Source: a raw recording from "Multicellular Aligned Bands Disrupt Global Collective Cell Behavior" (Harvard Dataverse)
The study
The authors confine primary pig aortic valve interstitial cells to circular collagen islands, nominally 400 µm across, microcontact-printed on polyacrylamide gels of about 20 kPa, and study how the cells behave as a group. The cell type is inferred from the paper; the files are unlabelled.

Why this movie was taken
It is one of several untreated islands imaged about daily on culture days 1-4, a separate experiment from the archive's 30-min time-lapses and calcium-depletion series. Medium was DMEM with 10% FBS, changed every 48 h per the paper. There is one panel, 10x phase contrast (grey), about 1 µm per pixel (inferred), with no fluorescent marker shown; a caspase dye was reportedly added before imaging but is not displayed. The four frames are at 0.0, 27.4, 50.8 and 80.1 h; day 1 is about 24 h after seeding. The island was relocated and cropped each day, so position, focus and optical contrast vary, and single cells cannot be followed between frames. Background was evened out and one fixed contrast applied; the black margin is outside the camera field. Islands 14-1 and 14-2 would be crops of one camera field, not separate dishes.

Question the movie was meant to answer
How, if at all, do the arrangement, shape and coverage of cells on an untreated island change over the days imaged?

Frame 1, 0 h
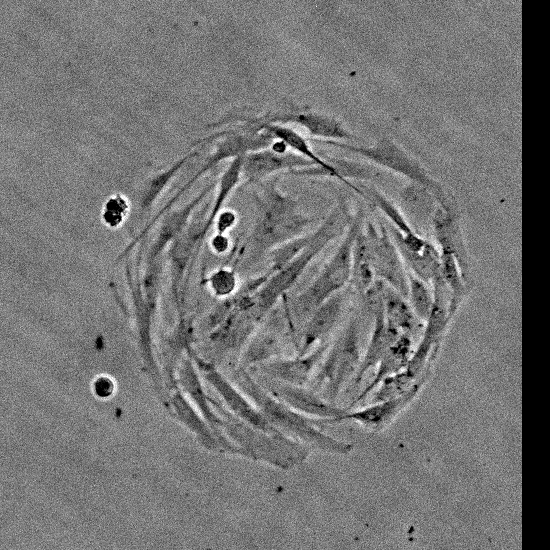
Valve interstitial cells are the fibroblast-like cells that maintain the aortic valve's collagen matrix. On stiff substrates they can become contractile myofibroblasts: actomyosin pulls through integrins on collagen, and cell-cell junctions pass tension to neighbours. Here the collagen disc offers adhesion while the surrounding bare polyacrylamide offers little, so the group has a boundary it can pull against but hardly cross. Imaging over four days asks whether this untreated collective keeps its coverage and organisation as the cells spread, divide, pull or die.

About a day after seeding, the cells have already spread into a nearly continuous sheet. At the rim, long spindle cells lie along the boundary in overlapping arcs, as expected when elongated cells align with an adhesive edge. Interior cells instead run obliquely, several fanning from the upper right, so circumferential order does not extend to the centre. The margin is partly straight-sided, consistent with taut cells spanning between anchorage points, although phase contrast does not measure force. A few rounded, haloed cells sit over the sheet or beside it; they may be unattached, dividing or dying. Dark granules in cells near the right edge could be vesicles, lipid or debris, and without the caspase signal they cannot be assigned to apoptosis.

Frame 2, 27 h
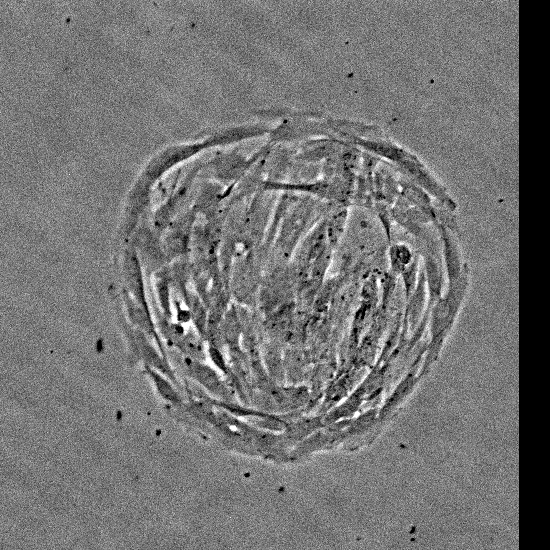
The cells have kept their grip on the whole island while closing into a more continuous ring. The group's outer extent is almost unchanged, so any contractile pull has not detached the sheet from its collagen. Long, curved cells now hug more of the boundary, and the notch at the lower right has largely filled in. Probably the rim cells elongated and slid along the adhesive edge, where bare gel blocks outward spreading, although a day's gap hides the route.

Inside, the broad diagonal fan has given way to a steeper arrangement: the mean interior axis has swung from about 35 degrees off vertical to about 13, yet the cells follow it no more tightly than before, and a few still lie crosswise. Interior outlines are faint, so the finer, more granular texture does not show whether the cells became smaller or more numerous; division, overlap or matrix deposition could each contribute, and no mitosis is caught. The haloed cells seen beside the island are gone, perhaps washed away. Dark granules are about twice as frequent and scattered through the whole sheet, and small rounded bodies sit in a bright cleft at the lower left; local retraction or death is possible there, but phase contrast cannot decide.

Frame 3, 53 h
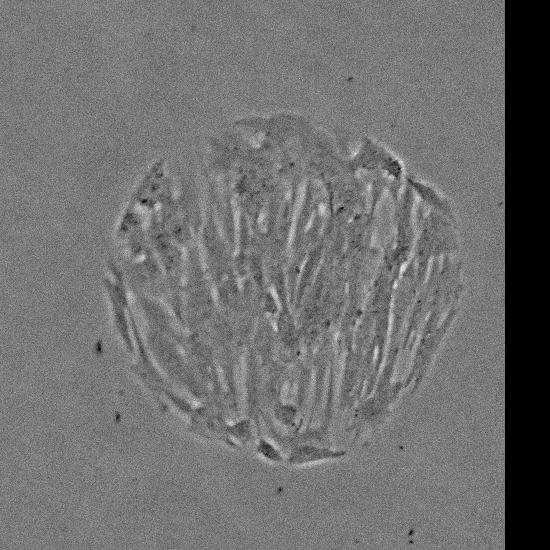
The collective has traded its ring-like wrapping for a single shared axis. Interior cells now lie as long, nearly parallel spindles running from the top to the bottom of the island, tilting slightly on its flanks, where at 27 h they were mixed and partly crosswise. The change is greatest midway between centre and rim: there the boundary-following order has mostly gone (from 0.40 to 0.10, where 1 is perfect) and alignment along the common axis has risen from 0.13 to 0.44. Crowded fibroblasts in other cultures align by steric contact with neighbours, and aligned stress fibres and matrix can reinforce this; that is probably happening here, though neither is visible.

The rim has become less secure. The continuous arcs along the top are interrupted, with indentations at the upper left and upper right flanked by dark, granular cells, while circumferential spindles persist at the lower left and bottom. The upper-left indentation reaches about 40 µm inward and looks as featureless as bare gel, although cells elsewhere remain clear in this lower-contrast view, so collagen there has probably been vacated. Local contraction pulling the edge inward, or cell loss, could open such gaps. The island's overall width is kept, so this is local retraction at most.

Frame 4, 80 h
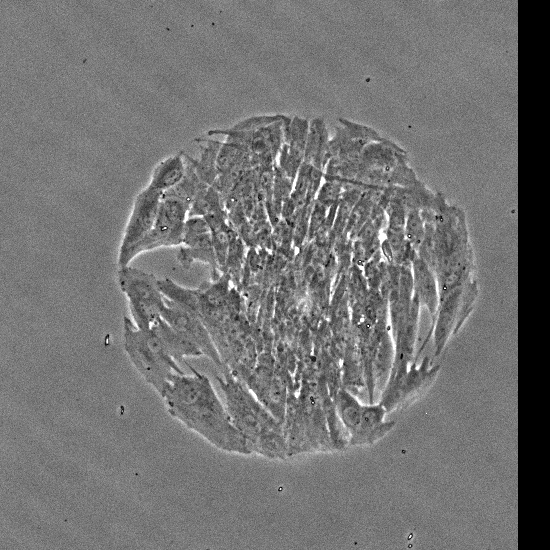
The sheet is now opening holes from within while keeping its grip on the island's perimeter. A gap roughly 90 by 40 µm lies just inside the left rim, bounded above by a smooth concave cell edge; a second, smaller one has opened among the oblique cells at the lower left, and narrower gaps separate tapered cells at the lower right. Arched edges and pointed ends suggest cells under tension between remaining anchors, so contraction that outpaces cell-cell or cell-collagen adhesion is probably tearing the layer locally, as shown in smooth muscle sheets, where contractile forces open holes (PMC10008632). Cell death or loss could also leave holes, and the openings formed between frames.

The centre has changed character too. It still favours the top-to-bottom axis, but less tightly than at 51 h, and the long spindles have given way to a compact, granular core of short profiles with slit-like spaces between them, flanked by broader, flatter cells whose nuclei are easy to see. Cells crowding inward or piling up could produce this, although sharper optics exaggerate the new detail. Cells at the lower left run obliquely, so the shared axis is strongest centrally, and one thin process crosses it near the upper right. Cells again occupy most of the upper indentations, with thin processes beside a small remaining dent at the upper left, so the rim was largely re-covered while the interior opened.

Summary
Valve interstitial cells are contractile, matrix-making fibroblasts. On a collagen disc surrounded by poorly adhesive gel, they can pull on their substrate and on each other but have little room to migrate outward. At 0 h, about a day after seeding, they formed a nearly continuous sheet with long cells curving along the rim and an oblique interior. By 27 h the rim was a more continuous ring, and the loosely ordered interior had already swung towards the top-to-bottom direction. By 51 h most interior cells lay tightly along that axis, and the upper rim was interrupted, with a bare wedge about 40 µm deep at the upper left. By 80 h the rim was largely re-covered, the centre had become a compact, granular core that kept the axis more loosely, and gaps had opened on the left and lower-right flanks, the largest about 90 by 40 µm. The group's outer extent hardly changed. Mutual alignment under crowding, followed by tension exceeding local adhesion, probably explains this sequence. Neither force nor adhesion was measured, and cell death could contribute to the gaps.

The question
The movie answers largely, for this island. Arrangement clearly changed: boundary-following order dominated outside the centre at 0 and 27 h, then a shared axis dominated the interior at 51 h and remained, weaker, at 80 h. Gel-borne specks keep their positions around the island to within about 2 degrees, so this is reorganisation, not a rotated dish. Shape changed towards long parallel spindles at 51 h; at 80 h short, compact central profiles coexist with broader flank cells. Coverage stayed nearly complete in outline, apart from the temporary rim loss at 51 h, but lost local continuity by 80 h. Three other untreated islands (28-1, 9-1, 19-2) also lost boundary-following order between 27 and 51 h, took a single axis, and had gaps or rim bays around a granular core at 80 h, so the sequence is not peculiar to this one. Daily frames cannot show cause or exact timing.

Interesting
1. Cells exchanged boundary-following order for one axis between 27 and 51 h, and the other three islands did so along different directions. Spindle-shaped cells in a disc have been modelled as a nematic with two defects placed symmetrically about the centre (PMC8767198), which would leave one axis between them. I am confident of the change, less so of this mechanism. Orientation maps from frequent time-lapse, across many islands, would track defects and test whether the axis is random.

2. The largest gap at 80 h lies between the compact core and the left flank, where orientation is mixed. Mismatched pulling directions may weaken the sheet there, but confidence is low: on islands 28-1 and 9-1 the largest opening is instead a bay in the rim near an end of the shared axis. Traction and monolayer stress maps before rupture, with myosin inhibition and a caspase signal, would separate tension from death.

3. At 80 h the core looks compact and granular beside flatter flanks, on this island and the others. Confined rat embryonic fibroblasts also pass from spindles to compact shapes and thicken (PMC8478414), so condensation is plausible, as are local proliferation and layering. Confidence is moderate for the compaction, low for its cause. EdU labelling and confocal stacks of nuclei and actin would test these.

